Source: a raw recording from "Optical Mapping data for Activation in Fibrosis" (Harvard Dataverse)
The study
The authors optically map electrical activation in atria of 7 animals, 3 control and 4 with a history of persistent atrial fibrillation (AF), each paced from four sites.

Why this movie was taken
It is one of that set, not chosen for what it shows. It films the epicardium of the left atrial roof of an isolated, perfused goat heart, animal G19013, after at least 6 months of induced AF; any arrhythmia was shocked away before pacing. Di-4-ANEPPS reports voltage; blebbistatin suppresses contraction. Pacing is from the 'bottom' (AV-groove side) electrode, which may not be at the screen bottom: S1 beats every 500-600 ms, then one premature S2. Stimulus instants are not given; analysis windows from movie start are 77-147 ms (last S1 beat) and 337-457 ms (S2 beat); listed coupling 240 ms, unverified. Left: raw fluorescence. Right: -dF/F against the first 40 ms, brighter = depolarised, black -0.3% to white 3.4%, Gaussian-smoothed. Field 17 x 17 mm, 85 µm per movie pixel before 2x enlargement. 500 frames, 1.98 ms each (6 camera frames averaged), covering 2.663-3.653 s of an 8 s recording. Dim areas are noisy; drift and motion are uncorrected.

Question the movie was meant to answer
When, where and in what pattern does the mapped tissue activate with regular and premature pacing from this site?

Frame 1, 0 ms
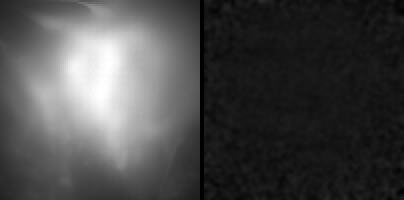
The left atrial roof is a thin, electrically coupled sheet of muscle. A depolarised myocyte passes current through gap junctions to its neighbours, bringing their sodium channels to threshold, so activation spreads as a wave; calcium current then sustains the plateau and potassium currents repolarise each cell. Wave speed depends on sodium channel availability, coupling and fibre direction. In other work, long-standing AF shortens atrial action potentials and refractoriness, and fibrosis between bundles can slow or divert conduction, though nothing here shows fibrosis directly. The experiment tests this sheet from the AV-groove side, first with a regular S1 beat, then with an S2 that may meet incompletely recovered membrane. Blebbistatin uncouples excitation from contraction, so di-4-ANEPPS fluorescence mainly follows voltage.

At this moment the myocytes are probably at rest in diastole, between beats: the voltage map is uniformly dark, with only fine noise and no depolarised region or front, in the close-up too. Because the signal is measured against these first 40 ms, flatness is partly built in and gives no absolute potential. The uneven raw brightness probably reflects dye loading, illumination and surface curvature rather than voltage, and the dim margins will report activation least reliably.

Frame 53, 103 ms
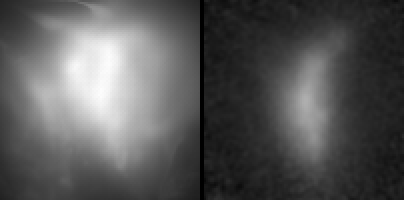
The roof myocytes have begun to fire the last S1 beat: a band of muscle about 10 mm long and 3-4 mm wide, mid-field, has depolarised while tissue on either side still gives little signal. The sheet stayed dark until about 91 ms, past the baseline period, which supports the diastolic reading. The band therefore appeared within about 12 ms, as expected when sodium channels are fully recovered.

The first signal rises at about 93 ms in the lower middle of the band, inside the field rather than at its edge, and then extends both ways along it, reaching the upper end at an apparent 1 m/s. This probably means that current ran fast along well-coupled, lengthwise fibres and is crossing more slowly between them. The start inside the field also fits a wave in deeper or endocardial muscle surfacing along this line, so the path from the electrode stays unresolved. The band's flank toward the brightly stained tissue fades gradually and the opposite flank is sharper, perhaps from uneven spread or a coupling discontinuity, but neither shows block or fibrosis. The faint rise elsewhere may partly be scattered light.

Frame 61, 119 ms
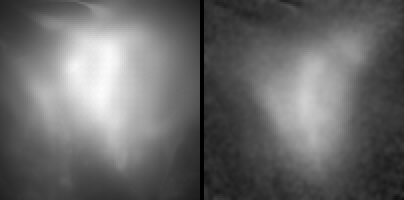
The S1 wave is now spreading sideways from the first band, recruiting muscle on both flanks into a depolarised wedge that is broad at one end and tapered at the other. Each flank advances only about 2 mm in 16 ms, an apparent 0.1-0.15 m/s. This supports slow cross-fibre conduction, although scattered light and obliquely surfacing deeper waves make that a rough figure. The once sharper flank moved too, so it was not a line of block. A patch beyond the band's broad end brightens mainly after 113 ms, either as a late extension or a second surfacing of the wave.

The sharpest margin now lies obliquely along the wedge's opposite side and creeps little. Poor coupling could slow current there, but it roughly follows the edge of the brightly stained muscle, so a change in signal quality could also explain it. The original band keeps brightening and shows no repolarisation. Single-cell upstrokes last only a few milliseconds, so this slow rise probably sums cells firing at different depths.

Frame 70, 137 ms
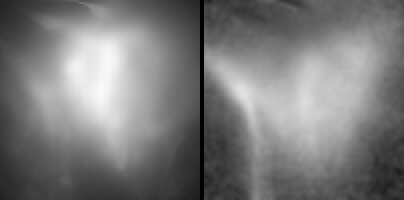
The S1 wave has reached one side of the roof beyond the old oblique margin, called lateral here only as a label because the anatomical orientation is not given. A narrow curved ridge of muscle, about 1 mm wide, is now among the most strongly depolarised tissue. The outer 3 mm of this border's upper part fired out to the field edge within about 5 ms, near 0.6 m/s if the wave travelled along the surface. That suggests faster, more lengthwise conduction, or near-simultaneous surfacing from deeper muscle. The lower part joined only around 131-134 ms, and the ridge then brightened largely in place.

The muscle beyond the ridge still gives little signal, so excitation is pausing there or has yet to arrive. Current leaving a bundle for poorly coupled or much thicker muscle could delay it, but block cannot be called yet. Because the ridge partly follows a stained streak, slight motion could exaggerate its brightness.

On the opposite flank the wave advanced 3-4 mm, at roughly 0.2-0.25 m/s, so it is now moving faster there than when it left the band. The first band stays depolarised, consistent with its plateau.

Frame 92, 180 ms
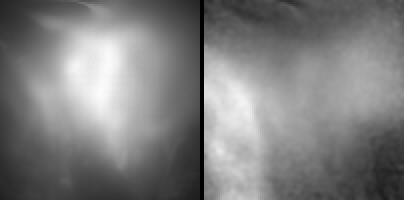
The S1 wave has now excited the muscle beyond the ridge, so conduction there was delayed, not blocked. The ridge broadened from 145 ms while a separate lower patch rose, and by about 158 ms the last quiescent pockets, at the field edge and lower corner, had filled. Covering some 4 mm in 15-20 ms gives roughly 0.2-0.3 m/s, but the separate patch suggests that current also arrived by another route, perhaps deeper muscle. The ridge now looks like the early-firing rim of this region, not a distinct bundle. Activation here outlasts the listed 147 ms window.

The first band meanwhile fades from about 145 ms, while the opposite flank, recruited later, stays brighter. Repolarisation thus roughly follows activation order, as potassium currents overtake calcium current, though drift could contribute. The sharp border persists, probably partly because late and early cells sit at different action potential phases; differences in dye signal may add to it. The lower opposite corner still shows no clear activation.

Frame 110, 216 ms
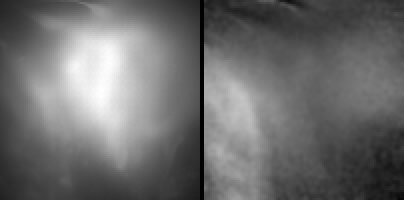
The roof myocytes are now repolarising together. Potassium currents outweigh the waning calcium current, and the depolarised signal declines smoothly on both sides of the sharp border over these 36 ms, far more slowly than it rose. No new front appears, so this is recovery from S1, with no re-excitation yet. The signal is still above the dark baseline, so many cells are probably only partly repolarised. Their sodium channels should regain availability as the membrane becomes more negative, setting what S2 will meet.

The late-activated lateral muscle remains brightest, consistent with its later start. Its early-firing rim and lower patch fade in step, each losing about a quarter of its signal, although the patch fired some 15 ms later. Repolarisation therefore does not simply mirror activation order there. The later cells may have slightly shorter action potentials, or current between coupled neighbours may be drawing their recovery together. The border persists while both sides fade, which suggests unequal dye signal helps create it, besides the delay. The opposite lower corner still shows no clear activation.

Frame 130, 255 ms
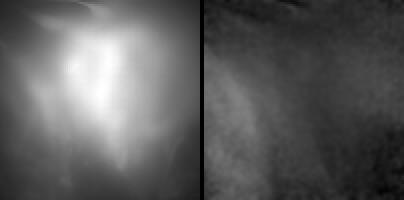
The roof myocytes are nearing the end of their S1 action potentials. Depolarised signal keeps falling steadily in every responding region, probably because potassium currents are completing repolarisation. The first-activated mid-field muscle has lost most of its signal about 150 ms after firing, while the later lateral muscle still carries a moderate one. No new front appears, so S2 has not yet captured this tissue.

Within the lateral muscle, the early-firing rim and the lower patch have both fallen to about 45% of their own peaks. Because the patch fired some 15 ms later, its action potentials are probably a little shorter, though slight motion could still colour the comparison. The sharp border softens but keeps its position as both sides fade, fitting a mixture of late activation and unequal signal.

If the remaining lateral signal is voltage rather than drift, this muscle should regain sodium channel availability last, making it a plausible place for S2 to slow. Refractoriness itself is not measured here.

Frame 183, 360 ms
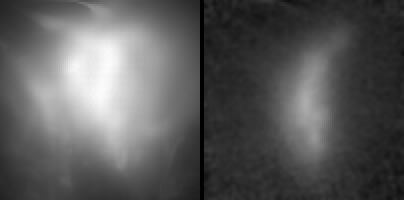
The premature S2 beat has captured the roof, probably because most of its myocytes had repolarised and regained enough sodium channels to fire. The S1 signal decayed to near baseline in mid-field muscle, while 10-20% of its S1 peak remained in much of the late-activated lateral muscle at about 340 ms. Its large fall since 255 ms suggests that the lateral signal then was mainly voltage, though drift may supply some of the remainder.

Between about 350 and 360 ms, a mid-field band about 9-10 mm long and 3-4 mm wide depolarised, much like the first S1 band. This repetition suggests that stable fibre architecture and entry from the pacing site set the pattern, with surfacing from deeper muscle still possible. The band fires about 256 ms after its S1 activation. If the listed 240 ms coupling is right, S2 had already lost some 15 ms between the electrode and this band.

The lateral muscle has not yet fired. Because part of its signal had not returned to baseline just before S2, incomplete recovery there remains possible.

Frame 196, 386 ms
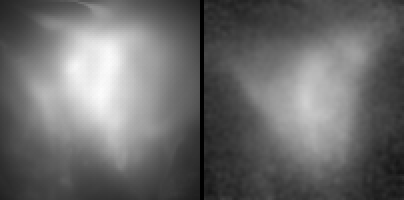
The S2 wave is spreading sideways from the mid-field band and rebuilding the S1 wedge, including the oblique lateral margin. This repeat at a much shorter interval supports a fixed cause, such as fibre architecture or tissue layering, though unequal signal quality would also repeat.

The flank facing away from the lateral muscle advances about 3-4 mm in 26 ms, or 0.12-0.17 m/s, only a little slower than S1 did on leaving the band. Farther out the difference grows: the middle of this flank conducts at about 0.16 m/s, against nearly 0.3 m/s after S1. Incomplete sodium channel recovery would slow S2 this way, but scattered light blurs both estimates. The patch beyond the broad end again rises separately, mainly between 372 and 382 ms.

Toward the lateral side, the upper oblique border has depolarised almost to the field edge, mostly after 378 ms, and faintly so far. The muscle below it remains largely unexcited, as during S1, so this could be repeated delay rather than block. The first band stays depolarised, consistent with its plateau.

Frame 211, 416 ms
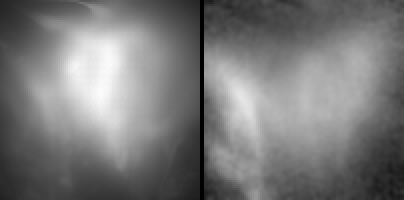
The S2 wave has crossed into the lateral muscle, so its earlier silence was delay, not block, and the S1 sequence is repeating. The curved rim depolarised faintly along its lower 6-7 mm between 386 and 392 ms. This near-simultaneity, apparently about 1 m/s or more, fits fast lengthwise conduction or surfacing from deeper muscle. The rim then brightened largely in place and broadened inward only after 406 ms.

A separate patch in the lower lateral corner rose around 406 ms while muscle between it and the rim was still dark, strengthening the case for a second, perhaps deeper, route. A pocket at the field edge is only now firing and the extreme corner has yet to fire clearly.

The lower rim fires about 261-265 ms after its S1 activation, against about 256 ms at the first band. Most of the excess over the listed 240 ms was therefore present before the band fired, and only some 5-10 ms was added between band and rim, though the stimulus times are unverified. The first band is fading, probably early repolarisation, as the opposite flank continues outward.

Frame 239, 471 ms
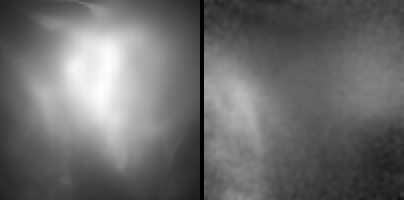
The S2 wave completes its spread through the lateral muscle while the first-fired tissue repolarises. The field-edge pocket is half risen by about 417 ms and the extreme lower corner by about 430 ms. That corner therefore fires about 275-281 ms after its S1 activation, against 261-265 ms at the lower rim and 256 ms at the first band.

The opposite flank shows the same lag: its last muscle, at the field edge, half rises between about 410 and 428 ms, up to 275-283 ms after S1. Extra delay therefore builds toward both ends of the path, not only in lateral muscle. Incompletely recovered sodium channels acting wherever coupling is weak would do this, although the corner is dim.

The flank keeps its signal as the mid-field muscle fades, so repolarisation again follows activation order. About 116 ms after firing, mid-field muscle keeps some 45% of its peak, almost exactly as it did after S1, so its premature action potential is not shortened to this level. No front returns to recovered tissue, so re-entry is not seen. The lower opposite corner still shows no clear activation.

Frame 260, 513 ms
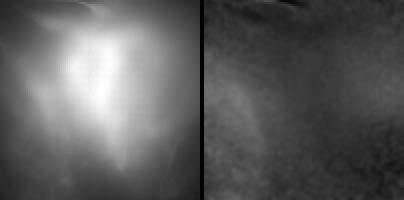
The roof myocytes are repolarising from S2, as potassium currents bring the sheet back toward rest. The depolarised signal falls smoothly over these 42 ms in the lateral muscle and on the opposite flank, while the already faded mid-field muscle loses a little more. No new front appears, so this premature beat has still not produced visible re-entry or an extra beat.

The lateral rim stays brightest about 120 ms after firing, and the extreme lower corner looks dimmer mainly because its whole signal is smaller. Muscle beside that corner, however, fired nearly 40 ms after the rim yet has fallen to a similar fraction of its own peak. As after S1, recovery there does not simply mirror activation. Late-firing cells probably have shorter action potentials, perhaps because earlier-recovering neighbours draw current from them, but weak signal in this dim region makes the difference approximate.

Paired dark and bright streaks strengthen again near one field edge from about 499 ms, beside a sharp stained structure. They also appeared while S1 was repolarising, so they probably reflect slight tissue movement that repeats with each beat, not activation.

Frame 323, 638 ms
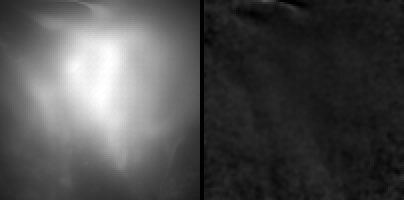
The roof myocytes complete their recovery from S2 and return to diastolic rest, as potassium currents finish repolarising the sheet. The lateral muscle and the opposite flank, the two late-firing ends of the S2 path, finish nearly together: both keep only a faint signal by 554-574 ms, stronger on the lateral side in part because its whole signal is larger, and both merge with the background by 638 ms. No new front appears, so the premature beat has triggered no visible re-entry or extra beat so far, despite the AF history.

The lateral rim is 80% recovered about 150 ms after its S2 activation, against about 163 ms after S1, and the later-firing lower patch shortens more, from about 156 to 133 ms. The first-fired mid-field band barely changes. Reduced calcium current and persisting potassium current could shorten premature action potentials, but they should act in the band too, so the order of firing probably matters as well. Drift could shift these end points.

The paired streaks persist while the muscle rests, which supports tissue displacement rather than activation.

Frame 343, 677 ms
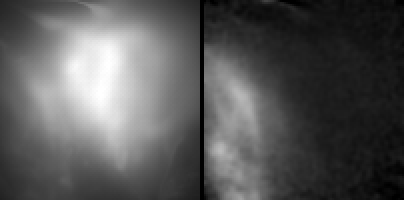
The lateral muscle has fired a new beat by a different route, so the sheet did not stay quiet after S2. Signal first appears at about 649-651 ms where the rim's lower end meets the field edge, and by 657 ms most of the rim has begun to depolarise. That is roughly 8-9 mm in 6-8 ms, over 1 m/s, fitting lengthwise conduction or near-simultaneous surfacing from deeper muscle. The lower lateral patch rises almost as early, and the two regions merge by 671-677 ms.

The mid-field muscle, first to fire in both S1 and S2, is still dark 20 ms later. This reversed order argues against ordinary capture from the pacing site. The rim fires about 260-272 ms after its S2 activation, so an ectopic beat or re-entry running outside the field are both possible. A sinus or escape beat is less likely so soon, because pacing at 500-600 ms normally needs a slower natural rhythm. Little spreads medially, suggesting delay at the old border in this direction too, but not yet block.

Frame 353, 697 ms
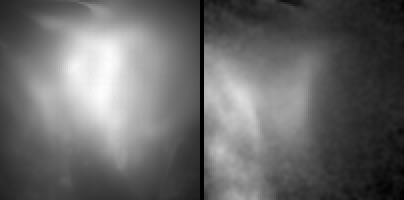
The new wave has crossed the old border into the mid-field muscle, so the medial quiet at 677 ms was delay, not block. Its front runs away from the lateral side, the reverse of S1 and S2. Crossing the border strip itself, under 2 mm wide, took almost 20 ms, near 0.1 m/s. Signal then spreads across a widening wedge, and over the whole interval the leading margin advances about 3-5 mm, at roughly 0.15-0.3 m/s. The slow strip fits poor coupling or cross-fibre conduction at the border, although deeper activation could blur the estimate.

From 691 to 697 ms the front sharpens and its upper end extends obliquely, perhaps along fibres or through deeper muscle surfacing. The opposite flank has yet to fire clearly.

The lateral muscle remains brighter than the mid-field muscle despite the reversed order. Unequal dye signal may contribute to the border, although the mid-field muscle is still brightening. The origin stays unresolved: ectopic or re-entrant activity from outside the field both remain possible.

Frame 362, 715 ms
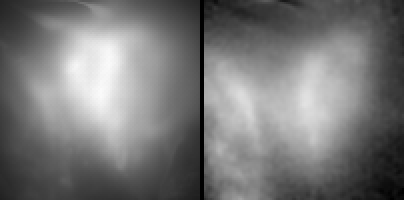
The new wave has crossed the mid-field muscle and excited much of the opposite flank, still travelling away from the lateral side. Until about 709 ms its main front covers roughly 3.4 mm in 13 ms, near 0.25 m/s, while its upper oblique extension pushes ahead. The flank then depolarises over about 3 mm in 5-9 ms, an apparent 0.4-0.7 m/s. S1 crossed this strip outward in a similar 4-14 ms, and only S2 was clearly slower over much of it. The flank is thus excited outward from mid-field in every beat, and its speed changes more with prematurity than with the overall direction of the wave. Fixed slow cross-fibre conduction cannot be the whole story; current may reach this flank along the oblique extension or through deeper muscle, surfacing broadly, while longer recovery permits faster spread than after S2.

The mid-field band now matches or exceeds the lateral muscle in signal, which weakens my 697 ms inference of unequal dye signal: the earlier contrast was largely activation order. The lateral muscle is dimming first, consistent with early repolarisation. The far field edge and lower opposite corner have not clearly fired, and the wave's origin remains unresolved.

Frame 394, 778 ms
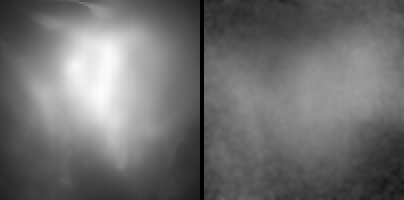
The new wave finishes crossing the roof and the sheet starts to recover from it. Its front covers the last 2.5-3 mm of the opposite flank in about 10-13 ms, roughly 0.2-0.25 m/s, reaching the field edge by about 725-735 ms. The faster spread through the middle of the flank was therefore local, which fits a brief surfacing of deeper current or a short lengthwise path.

The myocytes then repolarise as potassium currents overtake calcium current. Signal falls first in the lateral muscle, then in the mid-field band, leaving the late-firing flank relatively brightest by 768-778 ms. After S1 the lateral muscle faded last, and after S2 it was among the last, so reversing activation largely reverses recovery: broad recovery order follows firing order more than fixed regional action potential differences.

The lower opposite corner stays dark behind an oblique margin, sharp from about 725 ms. Its near-silence for waves from both sides, with at most a weak rise that scattered light could supply, argues against direction-dependent block; poor dye signal, inexcitable tissue or little muscle could explain it. No new front appears, so re-entry remains unproven.

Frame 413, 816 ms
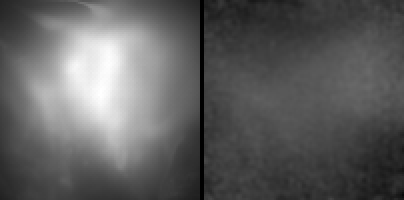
The roof myocytes continue to repolarise from the reversed beat, probably because potassium currents are bringing the sheet toward rest. Signal falls smoothly everywhere over these 38 ms. The lateral muscle becomes a weak haze first and mid-field follows, while the late-firing opposite flank stays slightly brighter, so recovery order still broadly follows firing order.

The spread is compressed, however: the flank fired about 50 ms after the middle of the lateral rim but passes half recovery only some 23 ms after it. Recovery is therefore more synchronous than activation, with shorter action potentials in late-firing cells. In rat ventricle, early-activated muscle likewise has the longest action potentials, an effect attributed to current between coupled cells and much weaker in pig (PMC3792354); here drift could exaggerate it.

The margin beside the silent lower opposite corner softens as adjoining muscle fades, fitting little voltage signal beyond it.

No new front appears, but this does not exclude re-entry: a repeat of the previous 260-272 ms interval would reach the rim only near 910-935 ms.

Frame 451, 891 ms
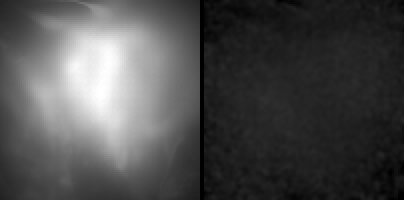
The roof myocytes finish repolarising from the reversed beat and approach rest, with potassium currents probably bringing them back while no new stimulus arrives. The depolarised signal declines smoothly: at 828-841 ms weak traces remain on the opposite flank and along the lateral rim, and by 879-891 ms both have almost merged with a near-baseline sheet.

The two regions empty nearly together, reaching 90% recovery within about 12 ms of each other although the rim fired about 50 ms earlier, which supports my 816 ms reading that recovery is more synchronous than activation. The rim takes about 200 ms to that level and the flank about 163 ms. At 80% recovery the rim's action potential lasts about 170 ms, against 150 ms after S2 despite a similar preceding interval, so premature timing alone does not explain recovery here. The rim now fires early instead of late, so the new direction of activation is a likely cause, though slow drift could stretch this tail.

No new front appears, but 891 ms is too early to test for a repeat of the previous interval.

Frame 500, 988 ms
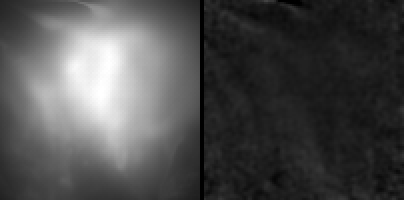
The roof myocytes stay at rest after the reversed beat, and no new wave arrives. The last diffuse signal sinks slightly, and no front crosses the rim or mid-field muscle near the predicted 910-935 ms or by 988 ms, about 337 ms after the rim last fired. This argues against sustained re-entry returning here every 260-272 ms. A single re-entrant cycle or an ectopic beat remain possible; a sinus or escape beat is less likely so soon after S2.

Faint streaks strengthen gradually over some 80 ms along the tapered edge of the brightly stained muscle and beside other stained structures. That is too slow and too tied to staining for activation, so the tissue is probably shifting slightly, perhaps through residual contraction or relaxation. Such drift makes my rim recovery time of about 200 ms less secure.

Overall, S1 and S2 shared one route from mid-field outward, S2 lagging increasingly toward both sides, and one reversed beat followed without visible sustained arrhythmia.

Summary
The left atrial roof conducts as a coupled muscle sheet: sodium current fires each myocyte, gap junctions excite its neighbours, and potassium currents restore rest. The sheet rested until about 91 ms. The last S1 beat then rose inside a mid-field band, ran along it at an apparent 1 m/s, left it sideways at about 0.15 m/s, reached the rim of the side labelled lateral here (true orientation not given) by 126-134 ms and filled that muscle by 158 ms. Signal had largely decayed by 340 ms, least completely on the lateral side. S2 raised the same band at 350-360 ms and followed a similar route, reaching the lower rim at 386-395 ms and the extreme lateral corner at about 430 ms. The sheet had recovered by 638 ms. From about 650 ms a third beat, of unknown origin, fired the lateral rim first, crossed toward the opposite side by about 735 ms and decayed by 891 ms. Nothing followed by 988 ms. Recovery broadly followed firing order but was more synchronous than activation, most clearly after the third beat.

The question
Partly answered. With S1 and S2 alike, muscle mid-field activates first as an elongated band (103, 360 ms), the wave spreads to both flanks (119, 386 ms), and the lateral muscle fires after a delay, rim first, with a separate lower patch (137-180, 416-471 ms). Measured at half rise, S1 covers the responding field in about 55-60 ms and S2 in about 75-80 ms, so the premature wave is slower but not visibly blocked. S1 outlasts its listed window by about 10 ms. S2 follows S1 by 256 ms at the band; if the listed 240 ms coupling is right, some 15 ms was lost before the band fired. The path from the electrode and the depth of conduction remain unresolved, the lower opposite corner never clearly activated, and fibrosis is not shown.

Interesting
1. An unpaced-looking beat starts at the lateral rim at about 650 ms, 260-272 ms after S2 fired there. It could be an ectopic beat or one re-entrant cycle outside the field; a sinus or escape beat is less likely at this interval. Extra beats with a changed activation pattern also follow S2 in a control heart and another AF heart of this dataset, so it need not reflect AF history. I am fairly sure its direction reversed, but unsure of its source. The pacing log, the full 8 s recording, a second camera view and surrounding electrodes would test this.

2. The first band rises inside the field and the lower lateral patch fires separately from the rim in both paced beats, while part of the opposite flank fires almost together in S1 and the third beat. Deeper muscle may supply parallel routes; moderate confidence. Simultaneous endocardial mapping, transmural electrodes and histology could show them.

3. S2's interval after S1 grows from 256 ms at the band to 261-265 ms at the lower rim and about 275-283 ms at both the lateral corner and the opposite field edge. Premature waves therefore slow toward both sides, perhaps through incomplete sodium channel recovery and poor coupling; moderate confidence for the delay, low for the cause. Late-firing lateral muscle also has the most shortened S2 action potentials, while the band's hardly change, so firing order may shape recovery. Varying S2 coupling, pacing from the other sites and motion-corrected mapping, then staining for connexins and collagen, would separate these causes.

